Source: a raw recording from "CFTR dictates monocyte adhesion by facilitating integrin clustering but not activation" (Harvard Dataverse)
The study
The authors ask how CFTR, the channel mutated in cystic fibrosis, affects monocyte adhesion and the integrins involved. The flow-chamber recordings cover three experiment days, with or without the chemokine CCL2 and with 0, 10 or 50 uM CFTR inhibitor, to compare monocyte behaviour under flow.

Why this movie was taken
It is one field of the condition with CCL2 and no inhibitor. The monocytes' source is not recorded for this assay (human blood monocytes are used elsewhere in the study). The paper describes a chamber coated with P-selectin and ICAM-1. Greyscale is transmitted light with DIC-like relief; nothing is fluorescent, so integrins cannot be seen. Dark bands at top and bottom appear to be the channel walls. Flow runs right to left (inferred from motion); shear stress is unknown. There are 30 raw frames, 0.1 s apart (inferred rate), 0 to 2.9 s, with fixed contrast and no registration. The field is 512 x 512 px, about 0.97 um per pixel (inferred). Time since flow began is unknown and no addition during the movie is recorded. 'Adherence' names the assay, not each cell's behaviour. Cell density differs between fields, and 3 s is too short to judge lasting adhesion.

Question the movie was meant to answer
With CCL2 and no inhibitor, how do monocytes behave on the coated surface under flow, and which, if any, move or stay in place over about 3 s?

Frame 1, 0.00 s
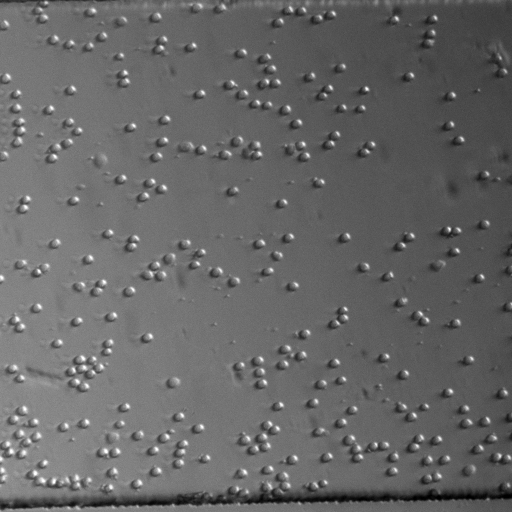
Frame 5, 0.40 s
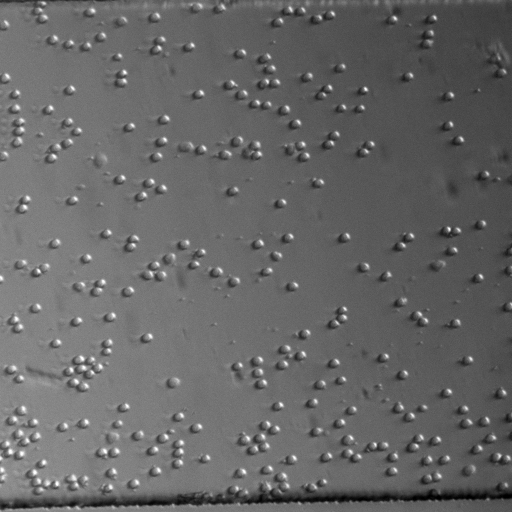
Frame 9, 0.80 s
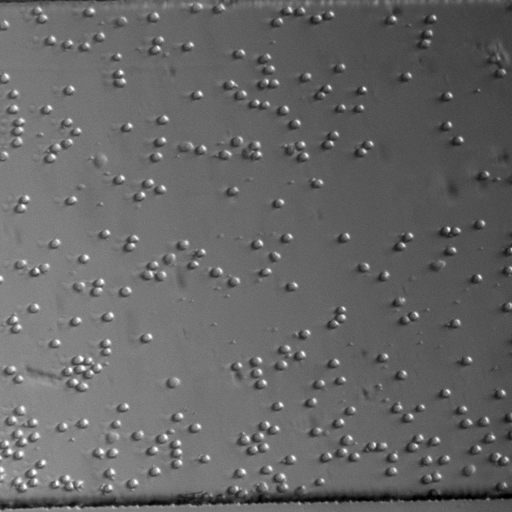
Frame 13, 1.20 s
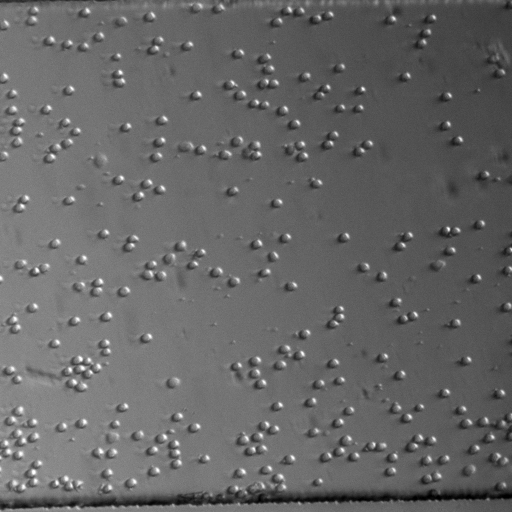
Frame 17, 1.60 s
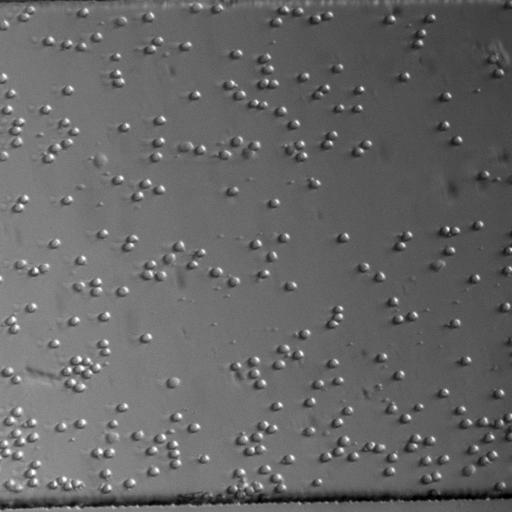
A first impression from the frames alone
Some 'held' monocytes may be chocked or anchored by a surface particle rather than arrested by integrins. Seen: two round cells with a small particle against their downstream side hold their position through all 30 frames, while several nearby round cells without a particle drift several micrometres. A third cell creeps early on and appears to slow as it nears small stationary particles. The cell at 2.30 to 2.50 s that stood still against a particle, then slipped around it and moved on, fits too. Inference: a grain on the floor could wedge a weakly bonded cell, or the particle could be cell-derived material that anchors it. Either would inflate a displacement-based 'adherent' count without integrin activation, and debris density could differ between fields and conditions. There are only a few cases, so chance is not excluded.

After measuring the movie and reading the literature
Held monocytes more often carry specks in front
By eye, monocytes standing still in flow had a small speck on their downstream side more often than moving ones (in this movie, 7 of 14 cells with such a speck were still, against 26 of 188 with none), but whether the speck stops the cell could not be shown.

Most monocytes in this field creep downstream, by a median of 6 px in 2.9 s; 39 of 229 stay within 1 px. Two of the reader's four cases hold: both cells move less than 0.1 px with a speck at the downstream edge. The third cell is one of the farthest movers (-12.7 px) and its speck rides on it. The fourth had no position; the best candidate is sliding round another cell.

I then scored shuffled crops with motion hidden. Here 7 of 14 cells with a downstream speck were held, against 26 of 188 with none; leaving out the two flagged cells, 5 of 12 (p=0.023). Three further movies from the same day show the same direction: 20 of 24 against 122 of 265 in all, odds ratio 5.3 stratified by movie, though only one has more than four speck cells. An automated score did not reproduce this, and ran the other way in that movie. Averaging three frames blurs specks on moving cells slightly, and keeping only tracks of 27 or more frames drops the fastest cells; either could add to the difference. I take the association as probable, for these four movies only.

Whether a speck stops a cell is untested in the direct sense: no arrest at a speck is recorded and integrins are invisible. A floor chock predicts that a creeping cell slows on reaching a fixed speck. In 78 encounters over four movies the change was +0.021 px/frame (null SD 0.038). This is weak evidence: there was no positive control, the shifted controls gave fewer encounters, the main movie alone leans towards slowing (-0.046, n=31), and a looser version showed slowing. In six moving cells picked by eye the speck also moved, though often less than the cell, so some of this material is cell-borne or dragged.

My reading, inferred, is that arrest explains the speck's place more than the reverse: a rolling cell turns attached material away from its front, a stopped cell does not. An attached front anchor is still possible. The nearest paper opened describes slings in front of rolling neutrophils and tethers behind, without comparing held and moving cells.

The effect on adherent counts would be limited: 26 of 37 held cells here had no speck. The source paper could not be read. Recordings of 60 s that follow specks through arrest, with filtered cells and beta2 block, would decide it.

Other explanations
1. Chance, scorer or imaging bias (about 20%). Crops average three frames, so specks on moving cells are slightly blurred; one scorer; the automated score does not reproduce the result and flags top or bottom sides in some movies. Against: pooled odds ratio 5.3 (p=0.001), 3.7 with ambiguous crops added (p=0.001), 5.0 with main, minus flagged and pale cells.
2. Cell-borne material or protrusion that anchors the cell (about 18%). For: the downstream-only association by eye. Against: 7 of the 14 cells with one in this movie still moved 2-6 px; order of events never seen.
3. Floor grain wedges a weakly bonded cell (about 10%). For: the two static pairs; some individual moving cells were slower next to a speck (e.g. 0.11 v 0.51 px/frame). Against: others were faster, and the pooled encounter test finds no slowing. That test is weak: the speck list is impure (128-247 per movie), shifted controls gave about 28 encounters against 78 real ones so the null is not well matched, and cells held throughout were not included.

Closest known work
Nearest opened: PMC4928115 (passages). Neutrophils rolling on P-selectin form load-bearing tethers behind and slings in front. Same: cell-derived material downstream of a rolling leukocyte. Differs: neutrophils, fluorescence, 6-10 dyn/cm2, thin strands, no held-or-moving comparison. Left as new: only the by-eye association of a downstream speck with being held over 3 s.
PMC13685610 (opened): integrin clustering and actin cortex; no speck effect in the passages read.
PMC3656870 (abstract only): monocyte arrest by anchored membrane tethers, measured by AFM; no specks.
PMC5349612 (abstract only): rotation of rolling cells tracked; no attached debris or arrest.
Marki 2021 (neutrophil-derived structures) appears only as a reference in PMC13685610; not found.

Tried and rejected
Global phase correlation followed the moving cells in x, so it is no drift measure. Automated sector score: confounded by cell shape and focus, mixed directions, right, top or bottom significant in some movies. Loose encounter test: slowing of -0.073 px/frame, not kept because halos of slow cells could be counted as specks (inference); the strict version gave per movie -0.046, +0.017, +0.096, +0.054. A pause-then-go search over full tracks gave one hit, (265, 105), with no speck visible. Left out after viewing in the second set: 13 junk crops and 8 ambiguous ones; cells with a neighbour downstream were excluded beforehand. First montage failed on a plotting error.

